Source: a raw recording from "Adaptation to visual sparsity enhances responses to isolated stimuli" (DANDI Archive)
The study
The authors use two-photon imaging of genetically targeted optic-lobe neurons in living, head-fixed flies viewing light and dark patterns. They ask whether and how ON (brightening) and OFF (darkening) motion pathways adapt to stimulus sparsity, that is, whether contrast changes are rare and isolated or dense.

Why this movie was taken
It is one of many recordings across cell types, made to compare responses along these pathways; it was not chosen for what it shows and may be uneventful. A SPARC-labelled subset of direction-selective T4/T5 neurons (R59E08 SPARC-I-GC6f with R42F06 and nSyb-PhiC31) expresses GCaMP6f, brighter with more calcium. Female, 2-7 days old; one optical plane. Top: fluorescence. Bottom: difference from each pixel's clip median (grey none, white brighter, black dimmer). One minute, starting 15.6 min into 17 min; 195 frames, four raw frames averaged each, about 0.31 s apart (from the stated 13 frames/s; the file also carries a conflicting 3). Background subtracted, smoothed, fixed contrast; bleaching uncorrected. Stimulus identity and times, scale and orientation are not recorded. Speckle is photon noise; paired black and white edges may be tissue motion, faint stripes stray stimulus light.

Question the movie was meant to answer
Does calcium in the labelled T4/T5 neurons change during visual stimulation, and if so where, when and in which direction?

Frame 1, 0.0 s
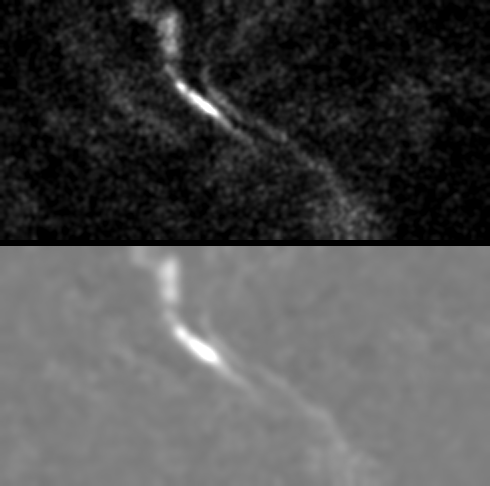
T4 and T5 neurons are the first direction-selective cells in the fly's motion pathway. From other work, T4 dendrites in medulla layer 10 compute the motion of brightening edges, and T5 dendrites in lobula layer 1 that of darkening edges. Each dendrite combines columnar inputs with different delays, so its preferred direction depolarizes it and admits calcium through voltage-gated channels. Axons carry the signal to one of four lobula plate layers, sorted by direction. The recording asks whether visual stimulation changes calcium in these cells, within a study of how sparse or dense contrast history adjusts their responses.

Because SPARC labels only a subset, a few fine processes stand out from dim surroundings: one intense neurite continuing into a thicker segment, and a fainter process running alongside and then away toward a diffuse patch, possibly out-of-focus arbor. I cannot assign them to T4 or T5, or to axon or dendrite.

The clip opens with GCaMP6f in the intense neurite well above its own clip median, and the neighbour slightly above. The lack of matching dark edges argues against a sideways shift, so calcium is probably raised here, perhaps mid-response; focus drift or later bleaching could also contribute.

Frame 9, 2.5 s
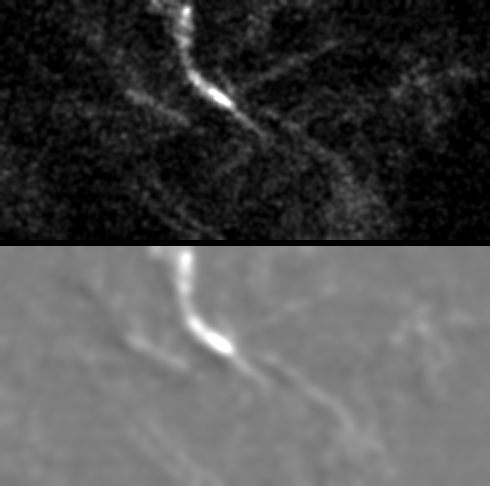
The brightest T4/T5 neurite probably completes one calcium response and begins another. Its GCaMP6f signal falls within about a second, stays low through 1.5 s, then climbs steeply by 2.2 s and remains high at 2.5 s, so bleaching cannot explain the high opening level. Focus is clearly shifting, since fine side processes come and go and the tissue shifts sideways. Yet the neurite stays thin and traceable while dim, then looks broad and blurred at 2.2 s but far brighter, which favours a real calcium rise over refocusing alone.

A separate short process brightens earlier, by 1.5 s, and is weaker by 2.5 s; dark flanks beside it show that movement contributes. If its rise is real, the two processes are activated at different moments, as expected if motion reaches different receptive fields in turn or suits their directions differently. The neighbouring fainter neurite shows no comparable surge. Fast decay fits calcium extrusion plus GCaMP6f unbinding, but without stimulus times I cannot call the rise visually evoked.

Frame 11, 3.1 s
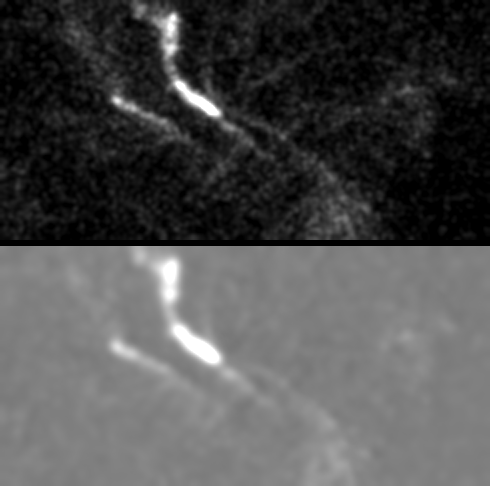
A jolt of the fly's brain, probably from muscle or gut activity, interrupts the T4/T5 signal here. The brightest neurite dims sharply at 2.8 s, appearing as a faint doubled outline, then returns at 3.1 s brighter and displaced. Its peak signal drops almost threefold within one frame and recovers in the next. Calcium extrusion and GCaMP6f unbinding could hardly produce that, since the same neurite took about a second to fade at the start of the clip. The doubling points to displacement during the averaged frames, and the lost signal to a brief excursion in depth. The short process instead strengthens through 2.8 s and sharpens by 3.1 s, while the fine lower processes disappear, as expected if neurites at different depths enter and leave focus.

This dip is therefore not a calcium event, but it does not explain the slower climb before it. Missing dark edges alone do not exclude movement in depth, so the neurite's higher signal at 3.1 s than at 2.5 s may include a calcium rise or simply better focus. No visually evoked response can be identified.

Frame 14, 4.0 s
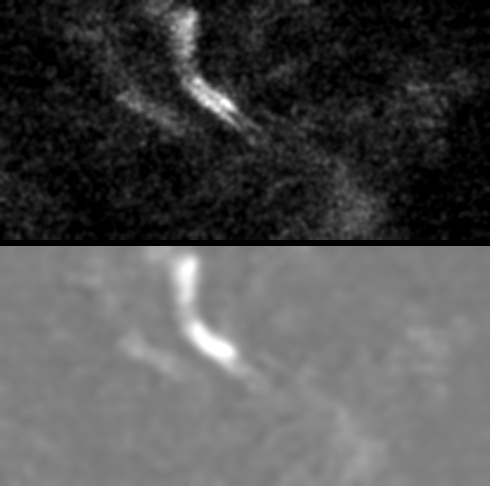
The fly's brain keeps shifting, so the T4/T5 arbor is sampled at slightly different places and no calcium event can be separated out. The bright neurite dims at 3.4 s, shrinks to a thin strand at 3.7 s, then returns broad and displaced at 4.0 s, when the whole tissue has moved sideways. The short process fades, sharpens and blurs again on a different schedule, while a side branch and a pair of deeper or shallower strands appear only transiently. The parallel lines within the neurite at 4.0 s are probably one process caught at several positions during frame averaging, though a small bundle is possible.

The thin, dim strand at 3.7 s still looks sharp, so the plane may be grazing the neurite's edge or catching a finer neighbour; some fall in calcium is also possible over these two frames. The neurite stays above its median throughout, which would fit raised calcium beneath the movement, but this stretch cannot prove it.

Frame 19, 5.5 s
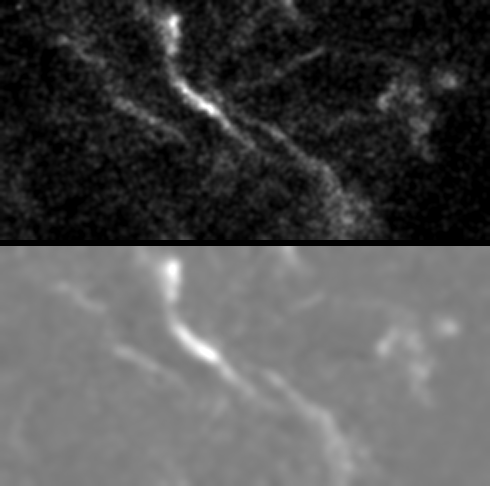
The T4/T5 arbor is still riding on brain movement, at its greatest sideways displacement at 4.3 and 4.6 s and largely back in place by 5.2 s. Fine processes are crisp at 4.3, 4.9 and 5.5 s and blurred at 4.0, 4.6 and 5.2 s. This alternation switches with every frame, so it may be aliased or come from the frame averaging, and it cannot establish a rhythm of heart, gut or muscle. At 4.6 s the bright neurite dims just as the short process strengthens, then both reverse by 4.9 s. That could be neurites at different depths trading places in focus, but a single exchange is weak evidence. The bright neurite is a single strand at 4.3 s, supporting smear rather than a bundle as the source of its earlier parallel lines.

The sharper moments reveal more anatomy: the fainter neurite runs into the diffuse patch, and a fine branch extends toward a lumpy cluster, possibly a terminal or dendritic arbor. That cluster is brightest at 5.5 s, more than in the other crisp frames, so a local calcium rise is possible. One frame coinciding with better focus cannot establish it.

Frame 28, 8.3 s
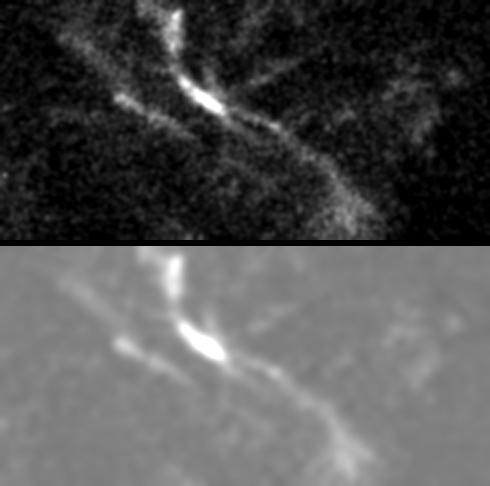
Several T4/T5 processes now change independently while the tissue has largely stopped shifting sideways, so separate calcium signals and small depth changes are both possible. The lumpy cluster stays above its median through 6.8 s, when it is most sharply resolved, then fades and blurs by 8.3 s. Meanwhile the fainter neurite, weak at 6.8 s, becomes a crisp continuous strand by 7.4 s, and the patch it enters brightens with it. Opposite changes fit arbors at different depths leaving and entering focus, but they also fit two neurons active at different times; the shared rise of strand and patch suggests one cell. The cluster's loss of definition argues against extrusion alone.

The bright neurite dims to a thin strand at 6.8 s and is brightest and broadest at 8.3 s. Its far end becomes less distinct as the middle brightens, so a tilt or refocus may contribute alongside calcium entry.

At 7.4 and 8.0 s the fainter neurite lies right beside the bright one as a separate process, so my preference for smear over a small bundle at 4.0 s was too strong.

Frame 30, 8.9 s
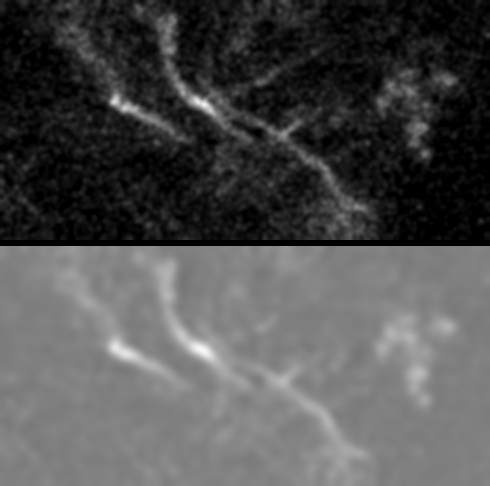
Calcium probably falls in the bright T4/T5 neurite while other processes are refocused around it. The neurite loses about half its excess signal between 8.3 and 8.9 s, yet becomes thinner and better defined, with a tapering tail separate from its neighbour. Defocus would tend to blur it, and the tissue barely moves sideways, so extrusion and GCaMP6f unbinding are the simpler explanation; a plane grazing its edge could still look the same.

The lumpy cluster, still a faint haze at 8.6 s, returns as discrete lumps at 8.9 s, while the fainter neurite sharpens and shows a short side branch pointing toward the cluster. This quick return of structure supports defocus as part of the cluster's earlier fade. The lumps suggest terminal boutons or dendritic tips, but a gap leaves their parent neurite unproven.

The short process brightens and sharpens by 8.6 s, then holds roughly steady. A faint pair of strands appears clearly only at 8.6 s, so some depth shift, or a brief signal of their own, remains possible.

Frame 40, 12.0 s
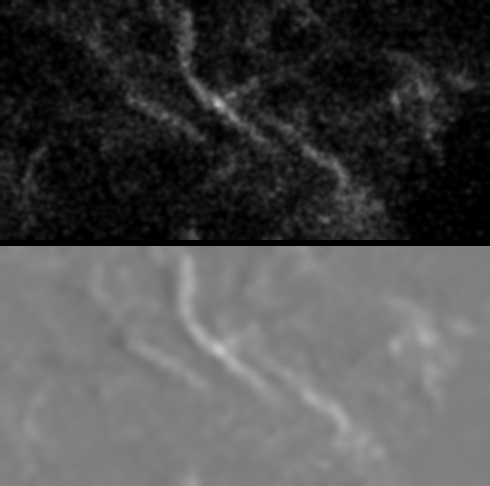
The brightest T4/T5 neurite gives its best candidate for a calcium rise so far. It nearly vanishes at 9.8 s, strengthens to 10.5 s, dips at 10.8 s and peaks at 11.1 to 11.4 s. By 11.4 s the fainter neurite and lumpy cluster are again nearly as well placed and resolved as at 8.9 s, yet the bright neurite is far brighter and the short process dimmer. A selective rise fits calcium entering one neurite. The planes are not identical, however, since the fainter neurite's side branch has faded.

The neurite's excess signal then roughly halves by 11.7 s, with the cluster still resolved and only a small displacement. That pace is at the fast end of what GCaMP6f shows here, so extrusion may account for much of it. The dimmer view at 12.0 s is less readable, because the whole arbor has shifted sideways and the cluster dims too. A curved process has come into view.

At 9.8 s a fine strand arches from near the bright neurite almost to the cluster. That partly closes the gap I noted earlier and makes this strand, rather than the fainter neurite's side branch, the likelier parent.

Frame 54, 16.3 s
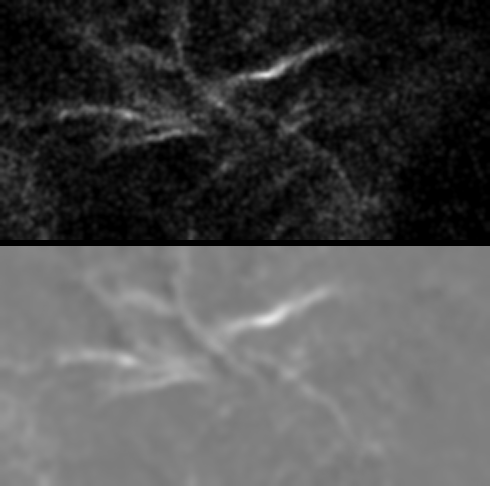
The fly's brain shifts sideways and probably in depth from 12.0 to about 15.4 s, then settles, and the T4/T5 processes that remain bright after that are more likely active. The formerly brightest neurite is still moderately raised at 12.6 s, then much dimmer at 13.5 s while its fainter neighbour sharpens. The lumpy cluster weakens too, so movement and falling calcium cannot be separated here.

The fine branch beside that neurite, faint at 12.0 s, outshines it by 13.5 s. By 15.7 s a long, intense process occupies the same course, brighter still at 16.3 s; its shape matches the branch that reached toward the lumpy cluster earlier, so it is probably the same one. The short process meanwhile gives way to a fan of fine neurites, diffuse at 15.7 s and resolved at 16.3 s.

By then the surrounding dim neurites have regained much of their ordinary pattern, so the intense process and the fan are probably gaining calcium on top of a recovered view. Refocusing could still reveal some of the fan, since the tissue has not fully returned to place, and without stimulus times no visual response can be identified.

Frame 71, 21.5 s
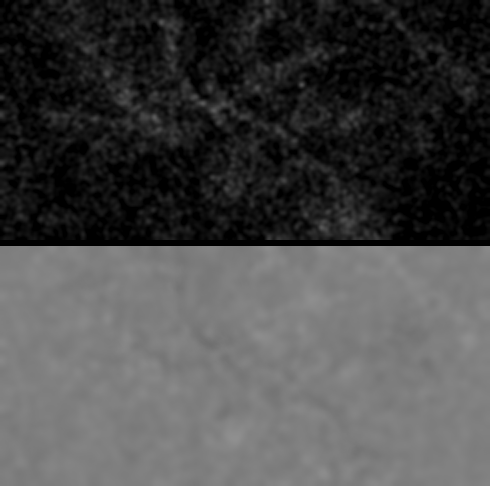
The T4/T5 processes fall quiet one after another, and by 21.5 s the labelled neurons are close to their medians. The surrounding dim neurites and diffuse patch keep their places as this happens, so falling calcium explains the fading better than the plane leaving the arbor.

The intense process stays well above its median from 16.3 to 20.6 s while its surroundings turn over. The fan of neurites broadens at 17.2 s, thins to one strand by 18.2 s and is nearly gone at 19.1 s, just as the crossing neurite, which follows the course of the earlier bright one, becomes crisp. A short strand near it brightens at about 20.0 s. At 20.6 s a curved process below the others and a second process at the edge of the field flare together; both last through 20.9 s, are weaker by 21.2 s and are gone by 21.5 s. Such brief, staggered flares fit calcium transients in separate neurites, and the intense process's persistence fits repeated or sustained entry, although a thicker or tilted process would also tolerate small depth shifts.

A faint strand emerging elsewhere at 21.5 s shows that some refocusing cannot be excluded. Without stimulus times I cannot say whether a stimulus ended.

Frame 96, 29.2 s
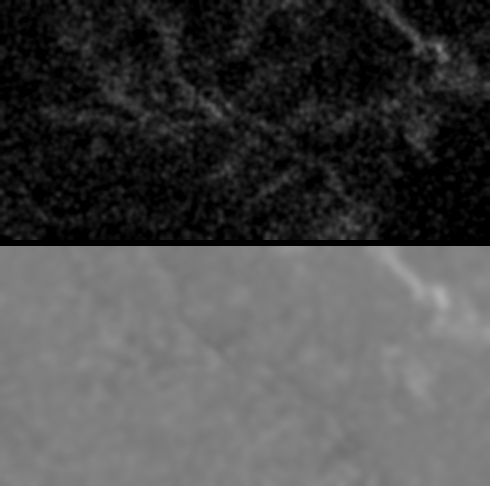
A T4/T5 process at the arbor's periphery, away from the earlier bright neurites, probably gains calcium between 28.0 and 29.2 s. It brightens gradually over more than a second, along a bent stretch ending in a small swelling, with weaker rises in the haze beyond the swelling and in a separate patch nearby. That patch lies where the lumpy cluster was, so the same arbor may be waking again. These could be branches of one cell, but no visible link shows that.

The faint central neurite and the diffuse patch change little and the tissue stays in place, which favours a local rise over a depth shift. A dim strand already lay on this course at 21.5 s and brightened modestly near 24 s, so the process was probably in view all along. A few fine strands also become clearer at 29.2 s, so a slight tilt could contribute.

Before this, the dim arbor stays near its medians from 21.5 to 28.0 s with only small shifts. The labelled neurons are quiet here, from lack of a suitable stimulus, direction or receptive field, or from adaptation.

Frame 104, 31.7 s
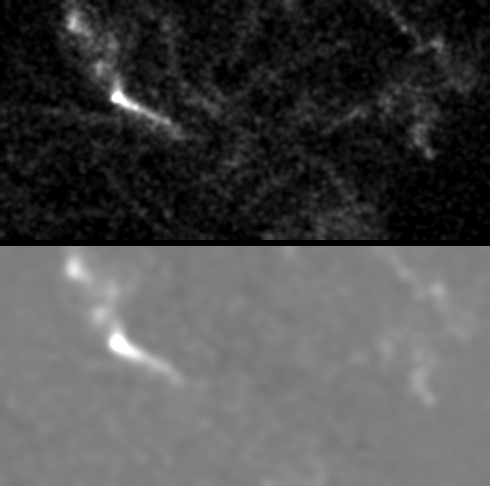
A T4/T5 neurite with beaded processes beyond its swollen end probably fires a large calcium transient at 31.7 s. By its place and shape it is the short process seen in the first twelve seconds. Its course is only weakly raised at 31.4 s, then becomes the brightest structure here within about 0.3 s, as GCaMP6f can. The peripheral swelling, hooked branch, diffuse patch and background strands remain in place, which favours selective calcium entry over a change of plane.

Two parallel strands elsewhere brighten just before it, strongest at 31.1 s, weaker at 31.4 s and almost gone at 31.7 s. I read them as another brief signal rather than proof of depth change, although the central neurite loses some definition and a small focus shift cannot be excluded.

The peripheral process stays elevated through 30.8 s, then weakens by 31.7 s. The separate patch resolves by 29.5 s into a lumpy, hooked branch that matches the earlier lumpy cluster, and it persists while the neighbouring process fades. Staggered activity in several neurites would fit motion crossing successive receptive fields, but no stimulus is recorded.

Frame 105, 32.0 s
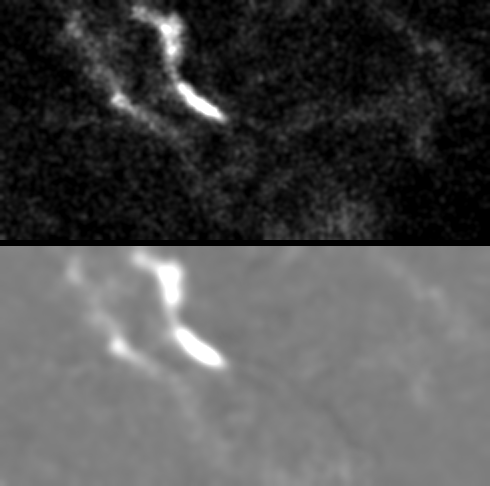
The original bright T4/T5 neurite, beside the one that peaked at 31.7 s, probably fires next. It goes from almost nothing to the brightest structure here within about 0.3 s, as a thick segment leading through a narrow neck into a lumpy, bent stretch that could be terminal or dendritic. Its course and bend are those of the neurite that dominated the first twelve seconds. The short process stays in place but dims, by about a third in one frame, a pace GCaMP6f can follow as calcium is extruded. The absence of displaced copies elsewhere, and background neurites that keep their pattern, argue against a sideways slip or a large change of plane.

Motion crossing adjacent receptive fields could activate two neurons in turn like this, as could two directional preferences within one stimulus. The distant hooked branch and crossing strand become less distinct and a faint continuation of the dimming neurite emerges, so a small depth change may add to the effect. The hooked branch's loss could equally be its own calcium falling. Stimulus times would be needed to call the handover visual.

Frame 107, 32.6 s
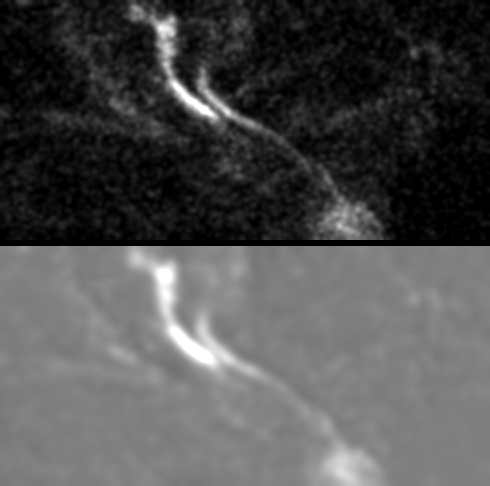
A third T4/T5 process joins the sequence: the fainter neurite lying beside the bright one gains signal, and so does the patch it enters. The strand emerges weakly at 32.3 s and by 32.6 s is crisp all the way to the patch, which brightens and becomes granular, peaking in the same frame. This shared rise makes it likely that strand and patch belong to one cell. The patch could be an arbor or a cell body; no dark nucleus is visible to decide.

The bright neurite peaks at 32.3 s, when its neck fills in, then dims and narrows but stays sharp as calcium probably starts to fall. The short process keeps fading, so the peaks come in the order short process, bright neurite, fainter neurite, within about a second. The tissue shifts slightly sideways, but the background neurites look much as they did through the quiet stretch before 28 s, so a return of the plane to some earlier depth does not explain this well. Sequential calcium entry into neighbouring neurons does, and would fit motion sweeping across their receptive fields or onset of a new direction, though a small focus change may sharpen the strand.

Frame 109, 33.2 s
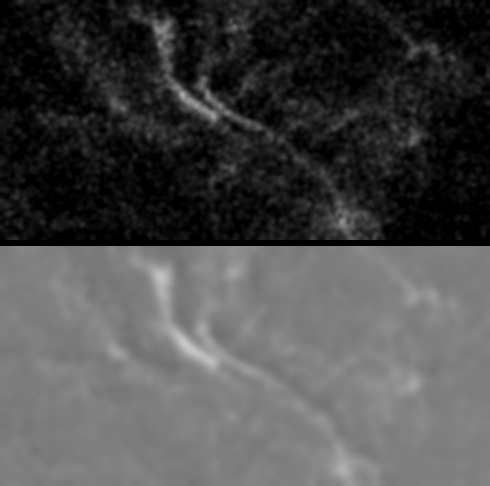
Calcium is probably being cleared from the paired T4/T5 neurites. The bright neurite loses almost half its excess signal between 32.6 and 32.9 s and two thirds by 33.2 s, a smooth decline with a time constant near half a second that GCaMP6f can follow. It keeps its width and nearly its position while dimming, so neither defocus nor sideways displacement explains the loss. The fainter neurite and the patch dim too, more slowly for the patch, as expected of cells that peaked slightly later or clear calcium at different rates.

A depth change cannot be ruled out entirely. The distant hooked branch and a short strand nearer the patch become slightly clearer, and at 32.9 s the fainter neurite looks kinked and a curved process near the bright neurite appears, so the brain moves a little.

As the patch fades, it resolves into a bright spot where the strand enters, with a faint curved rim beside it. That slightly favours a cell body, whose nucleus would exclude most GCaMP6f, but an arbor remains possible.

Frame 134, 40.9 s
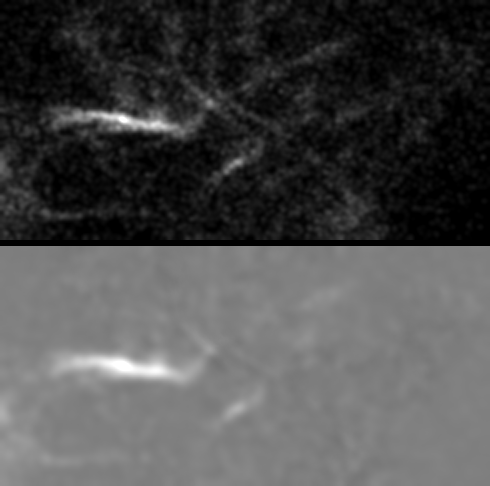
The T4/T5 arbor settles to its resting view, then several other processes light up in turn, probably through calcium entry. By 34.5 s the bright neurite has lost nearly all its excess signal while its neighbour is still a crisp strand. By 36.9 and 38.5 s the arbor sits close to its medians, apart from a weak short strand beside the patch around 36 s.

Short oblique strands then emerge by 39.7 s, one along the course of the process that was intense at 16.3 s. By 40.3 s this has weakened and a strand nearer the centre is brightest instead. At 40.6 s a third process, on the course of one of the earlier fan neurites, begins to rise; by 40.9 s it dominates, its hooked end reaching a crossing strand, while a curved process appears below. Each fades as the next brightens.

The nearly unchanged patch and the dim central neurites, which stay in place, make a change of plane a poor explanation for so large a local rise. Staggered activation of neighbouring neurons fits better and is what a moving stimulus could produce, but slight refocusing may add some strands and no stimulus time is known.

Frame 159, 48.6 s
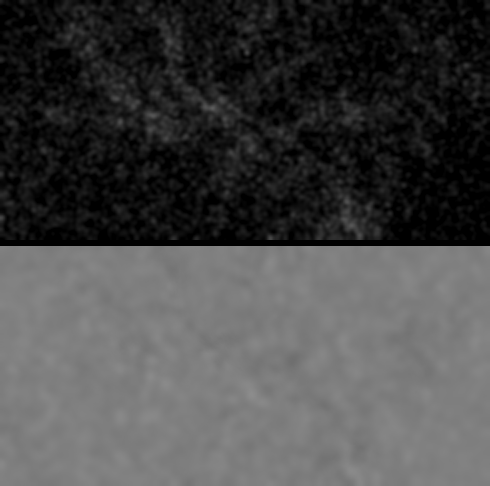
The intense T4/T5 process peaks after 40.9 s and reveals a branch before its calcium clears. At 41.2 s it is brighter still and sprouts a short side branch. By 41.5 s the signal runs up that branch through a sharp kink into the upper part of the bent central neurite, making one continuous lit course, though two cells overlapping in the plane could look the same. Shaft and branch then dim together from 41.8 to 42.5 s with a time constant near half a second, while keeping their shape and position. That fits calcium entering a neurite and its branch and then being extruded, better than the plane swinging away. The short oblique strand and lower curved process have gone by 42.2 s too, perhaps as their own signals decay.

The bent central neurite is modestly raised at 42.2 s in its upper part and further along shortly afterwards, and is back near its median by 44.9 s. Dark flanks at 42.2 s show slight movement, so spread of calcium along it is only suggested.

From 44.9 to 48.6 s the labelled neurons are quiet, apart from a brief sideways shift near 45.5 s. Without stimulus times, this could mean no stimulus, an unsuitable direction or receptive field, or adaptation.

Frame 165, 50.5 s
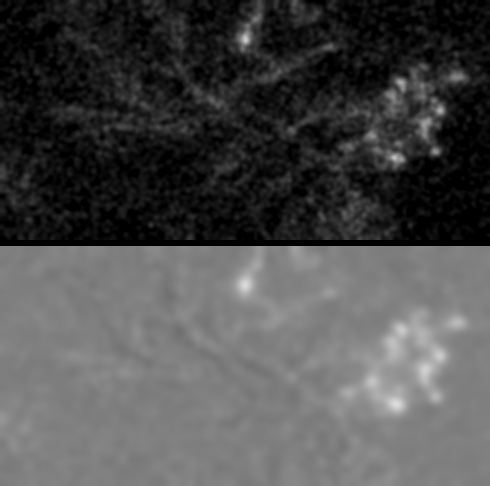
A compact T4/T5 arbor takes up calcium or is shifted into better view at 50.5 s. It covers the place of the earlier lumpy cluster and shares its hooked tail and outlying bead, so at least part of it is the same arbor, now with further beads along its lower side. Its bead-like swellings surround a dimmer centre, and their separateness fits boutons or dendritic tips better than the smooth cytoplasmic rim of a cell body. A faint patch lies there at 50.2 s, then brightens strongly within about 0.3 s, which GCaMP6f could follow. A separate neurite with a bright swelling brightens in the same frame. The diffuse patch changes little and the central neurite is still recognisable, so a local calcium rise is a good candidate.

Movement complicates this one. Paired edges along the neurites at 49.8 s show the brain jumping sideways, it is still displaced at 50.5 s, and several fine strands sharpen, so some depth change is likely too. Faint strands now approach the arbor and may include its parent neurite, but without a trace of continuity or stimulus times, no visual response can be claimed.

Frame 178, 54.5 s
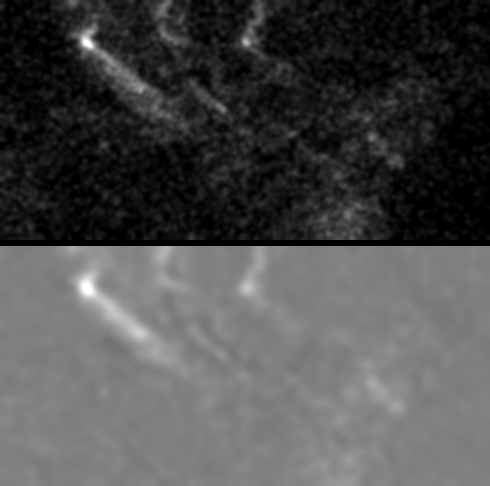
The beaded T4/T5 arbor separates into two parts that act at different times. Both parts and the neurite with the swelling fade by 51.1 s and are almost lost by 52.3 s, a pace that calcium extrusion and GCaMP6f unbinding could match. At 52.6 s only the hooked part returns, as discrete beads in the shape of the earlier lumpy cluster, while the lower beads and the swelling are still dark. The swelling and the lower beads follow at 52.9 s and peak together at 53.2 to 53.5 s, when the hooked part is already dimming. A faint trail from the swelling now leads toward the lower beads, making this neurite their plausible parent. Two neighbouring neurons activated in turn would explain the changing bead pattern without needing a cut at another level.

The patch then brightens by 54.2 s, and at 54.5 s a separate process appears strongly, sharp at one end and fading into blur along its length, as expected of a neurite tilted through the plane. The order again fits activity passing between neurons, but the tissue shifts repeatedly from 52 to 54.5 s, so depth changes contribute and no visual response can be isolated.

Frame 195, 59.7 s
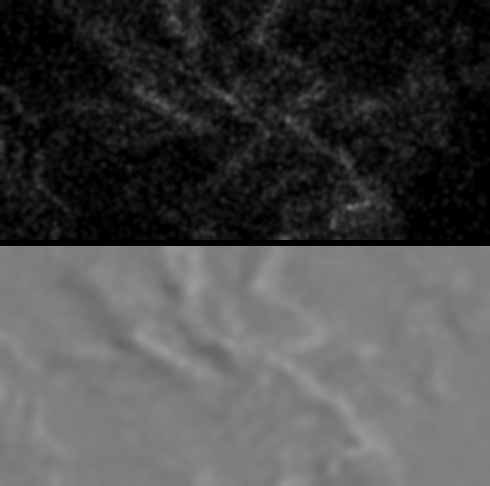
The central T4/T5 neurite, which follows the course of the original bright one, probably takes up calcium briefly at 56.3 to 56.6 s. It flares along one stretch, roughly halves its peak by 56.9 s and approaches its median by 57.8 s, a pace GCaMP6f could follow. The strand running to the diffuse patch stays crisp and is still strengthening at 57.2 s as the flare fades, so a general loss of focus does not explain the fall. This makes it a reasonable candidate for a local transient. However, the tissue sits sideways of its usual place and is returning during the flare, and the neurite with the swelling dims at 57.2 s and partly recovers by 57.8 s, so movement contributes. The tilted process loses most of its excess by 55.4 s but keeps its course, which fits extrusion at least as well as defocus.

At 59.7 s, paired edges show the arbor sliding sideways. The strand now meets a short bright edge and partial rim in the patch, again slightly favouring a cell body.

The clip ends without a response that can be tied to a stimulus; silence, adaptation and stimulus timing cannot be distinguished.

